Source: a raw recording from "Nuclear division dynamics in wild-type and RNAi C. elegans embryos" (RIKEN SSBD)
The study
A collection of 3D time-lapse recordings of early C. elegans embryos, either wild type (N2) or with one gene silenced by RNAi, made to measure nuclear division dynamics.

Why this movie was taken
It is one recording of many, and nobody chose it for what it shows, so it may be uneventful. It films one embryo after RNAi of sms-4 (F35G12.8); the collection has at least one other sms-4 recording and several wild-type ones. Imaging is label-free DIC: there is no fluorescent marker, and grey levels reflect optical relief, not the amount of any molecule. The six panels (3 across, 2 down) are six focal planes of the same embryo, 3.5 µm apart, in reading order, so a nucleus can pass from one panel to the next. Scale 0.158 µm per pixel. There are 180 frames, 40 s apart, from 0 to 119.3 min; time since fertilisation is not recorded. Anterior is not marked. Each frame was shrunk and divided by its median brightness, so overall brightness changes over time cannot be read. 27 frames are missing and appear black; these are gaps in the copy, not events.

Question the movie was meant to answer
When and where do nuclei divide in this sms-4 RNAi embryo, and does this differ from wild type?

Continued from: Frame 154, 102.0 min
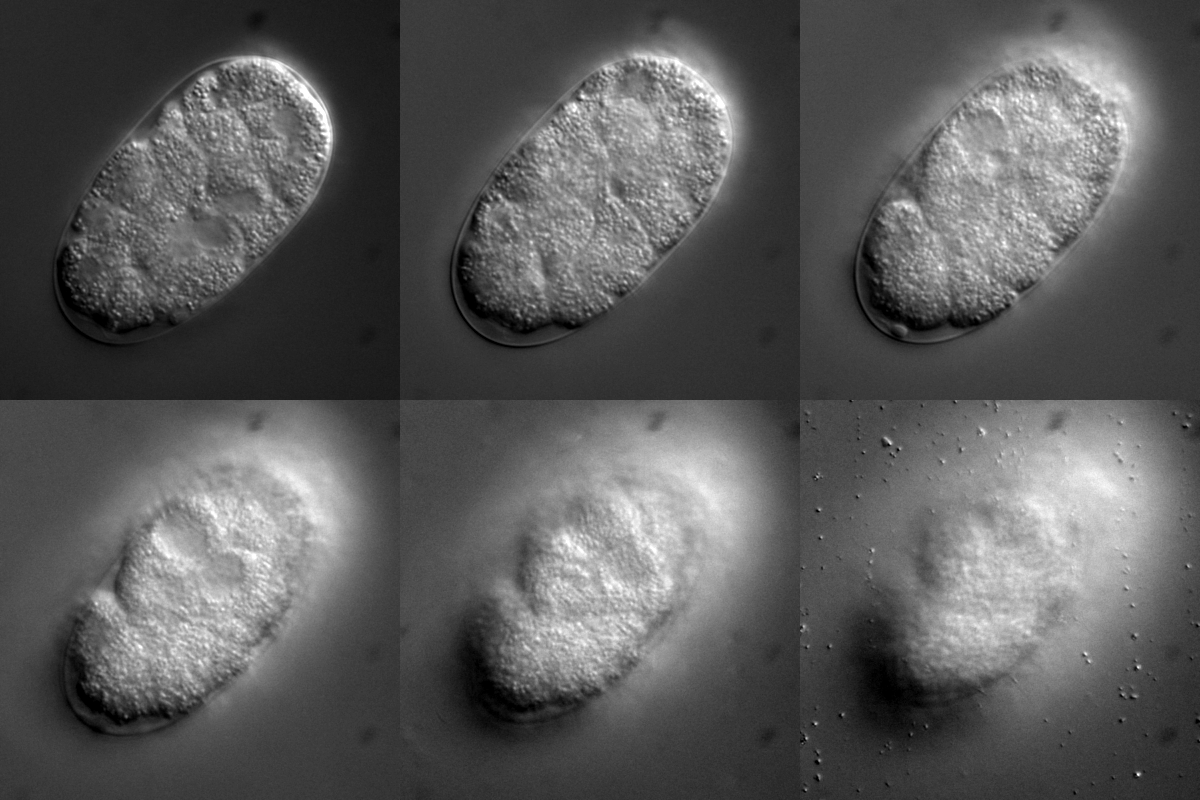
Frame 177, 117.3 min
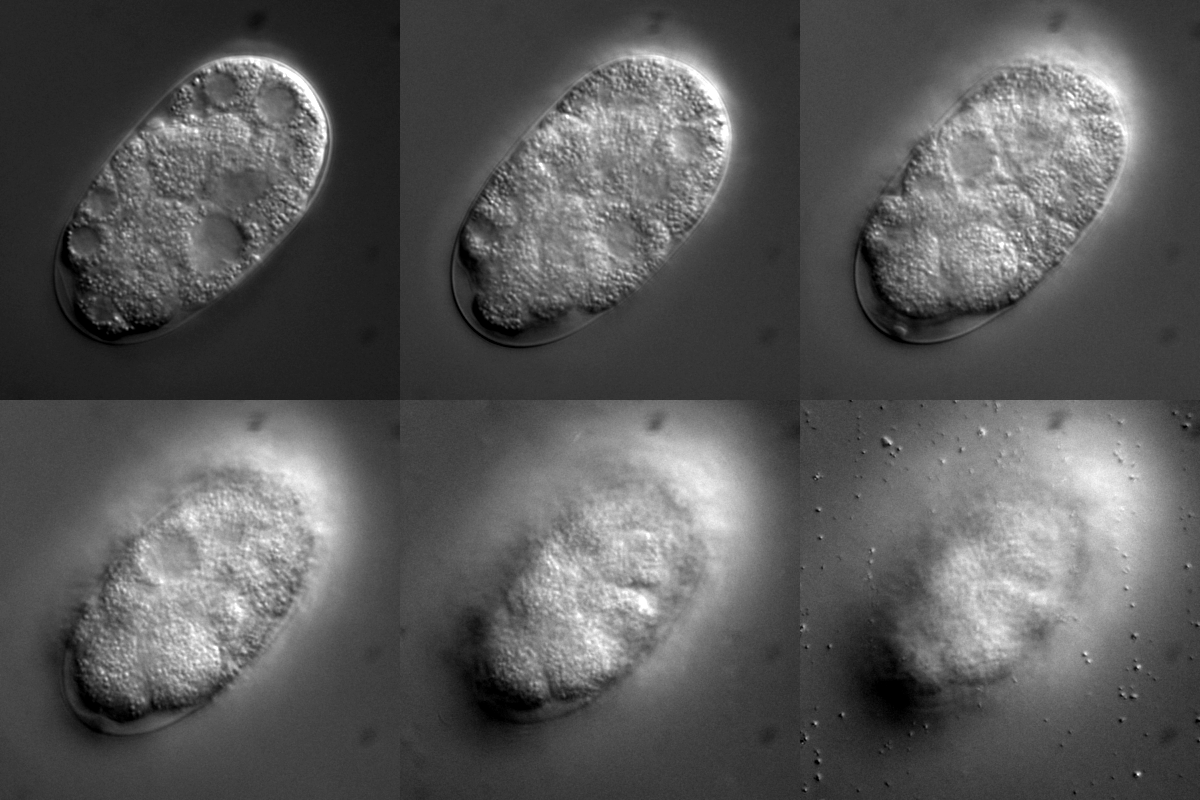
The embryo is ending another asynchronous division wave and returning to interphase, with nuclei of clearly unequal size. The deep flank cleft closed by 109.3 min. In the first plane, the mid-embryo clear zone stretched sideways around 107 min, lost definition at 109.3 min, and was replaced by a nucleus at 114.6 min, now sharp and about 9 µm wide. This could be one mitosis, but cells shifting in depth would look similar. Its neighbour remains diffuse.

Two round nuclei, about 5 and 6 µm wide, now sit side by side at the posterior, supporting the division inferred there. Smaller ones, about 4–5 µm, line an anterior flank, where a notch deepened after 112 min as cytoplasm withdrew from the shell. Unequal nuclear size could reflect missegregated chromatin, but normal cells also differ in size.

I can trace only about eight to ten nuclei, whereas wild-type recordings show well over twenty by this age. Division thus continues but is probably slowed or sometimes fails; hidden nuclei limit that comparison.

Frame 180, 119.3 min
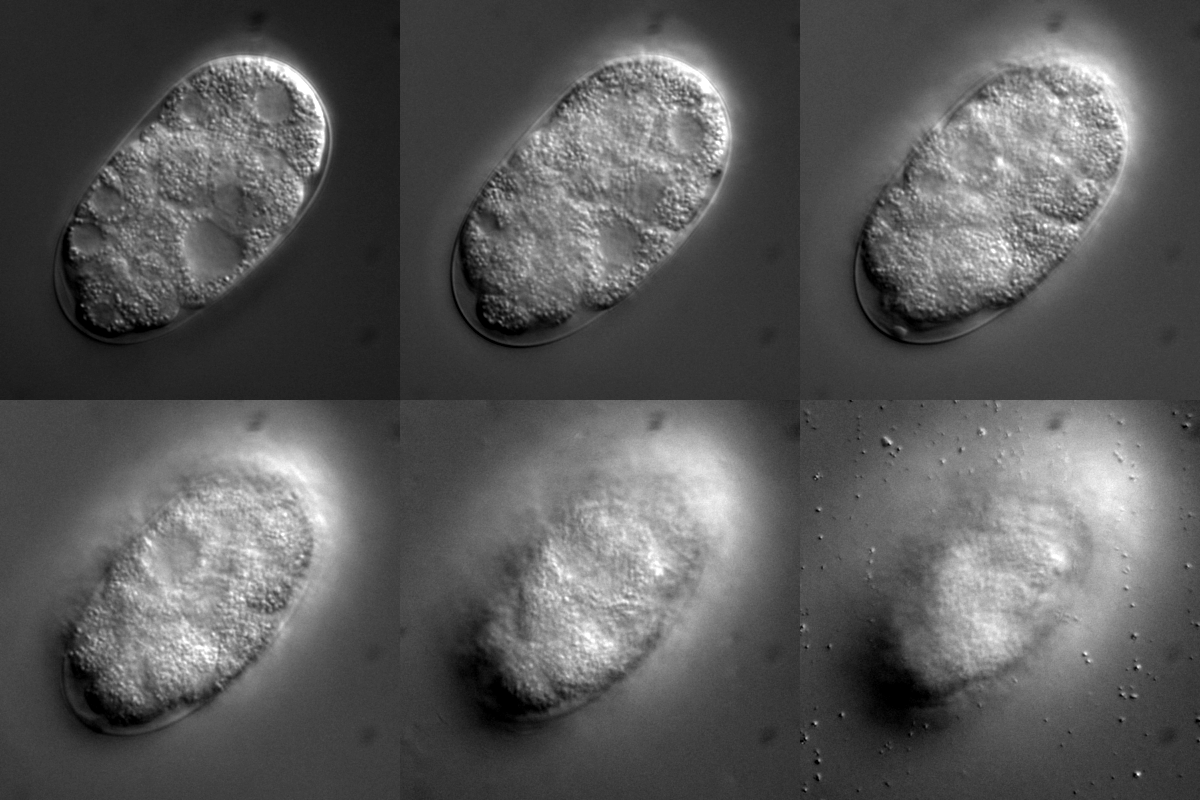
Neighbouring cells remain out of step at the end of the recording: some are still in interphase while others reshape as if for division. The mid-embryo nucleus is still intact and has broadened from about 9 to 10 µm, becoming angular, consistent with interphase import. The smaller posterior nucleus has lost its crisp outline, while its neighbour stays clear. It may be nearing envelope breakdown or have left the focal plane; the softened nucleus in the third plane is equally ambiguous.

Between these regions, a flank cell pulled away from the shell by 118.6 min, and a curved contact now encloses its shrinking clear zone. This suggests mitotic rounding or an early furrow, so "returning to interphase" was too general. A deep cleft in the fifth plane closed by 118.6 min, while an anterior-side notch deepened.

The embryo therefore keeps dividing despite the RNAi. Early misplaced nuclei, later unequal sizes and fewer nuclei than in wild-type recordings fit condensin loss, but missegregation was never directly visible.

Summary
The zygote coordinates nuclear cycles with cortical contraction: pronuclei meet, a spindle forms after envelope breakdown, and actomyosin furrows partition the cytoplasm. Here pseudocleavage was deep at 0 min, then relaxed as the pronuclei met by 4.0 min, probably moved by dynein. Their envelopes were gone by 6.7 min; the furrow cut in at about 10 min, and unequal cleavage had produced AB and P1 by 12.0 min. Daughter nuclei re-formed by 14.7 min beside the new boundary and stayed there. AB's envelope broke down at about 21–23 min; it elongated, skewed and furrowed by 26.7 min. P1 followed by 28.7 min, and the four cells compacted by 33.3 min. ABp and P2 showed clear nuclei only at 37–40 min.

Later cycles were less orderly. ABa cleaved at about 43–44 min while ABp lost its nuclear outline, and EMS divided along the long axis at 52–53 min. Further cleavage-like clefts opened at about 68–70 and 94 min, then largely closed as cells probably relaxed and adhered. A very large mid-embryo nucleus appeared at 60 min, another by 86–89 min. At 119.3 min nuclei of unequal size remained, with neighbouring cells out of step. Division continued, but successful chromosome segregation was never directly seen.

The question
Partly. The first divisions are clear: the zygote furrowed at about 10 min, AB at 25.3–26.7 min and P1 at 28.0–28.7 min. Their order, roughly 2 min lag and unequal size match two wild-type recordings. Three things differ. After first cleavage the nuclei became visible later and stayed 9–11 µm apart, whereas wild-type nuclei start 10–13 µm apart and reach about 21 µm within 7 min of furrow onset; the other sms-4 embryo also stays at 10–12 µm. Cycles are longer: first furrow to AB furrow took about 15–16 min, against 13–14, and AB to ABa about 17–18 min, against 13–14. Temperature was not recorded, so part of this could be experimental. Finally, only about eight to ten nuclei could be traced at the end, against well over twenty in wild type. After 60 min lineages could not be followed securely. Missing frames, hidden depth and DIC's inability to show chromatin limit this, and two RNAi embryos are few.

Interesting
1. Daughter nuclei flanked the first cleavage boundary, about 9 µm apart at 14.7 min and only 11 µm at 19.3 min, although the probable centrosome patches had separated to roughly 18 µm. Bridged chromatin may have held the nuclei back. I am confident of the position, less of the cause. Histone and tubulin reporters, filmed through anaphase in RNAi and control embryos, would test this.

2. Nuclei about 11–12 µm wide appeared at 60 and 86–89 min, when most wild-type nuclei measure about 6–9 µm. The other sms-4 embryo also ends with very large nuclei. They could be polyploid after failed segregation or furrow regression, or simply sit in large cytoplasms. Their size is fairly certain; their ploidy is unknown. DNA quantification with membrane and histone markers would separate these explanations.

3. EMS cleaved about 9 min after ABa (52–53 against 43–44 min), roughly twice the 4–5 min lag in wild type. Damaged or unequally inherited DNA, or a checkpoint response, could delay the P1 lineage more than AB's. Cell identities rest on position, so confidence is moderate. Lineage tracing, with and without checkpoint depletion, would test this.

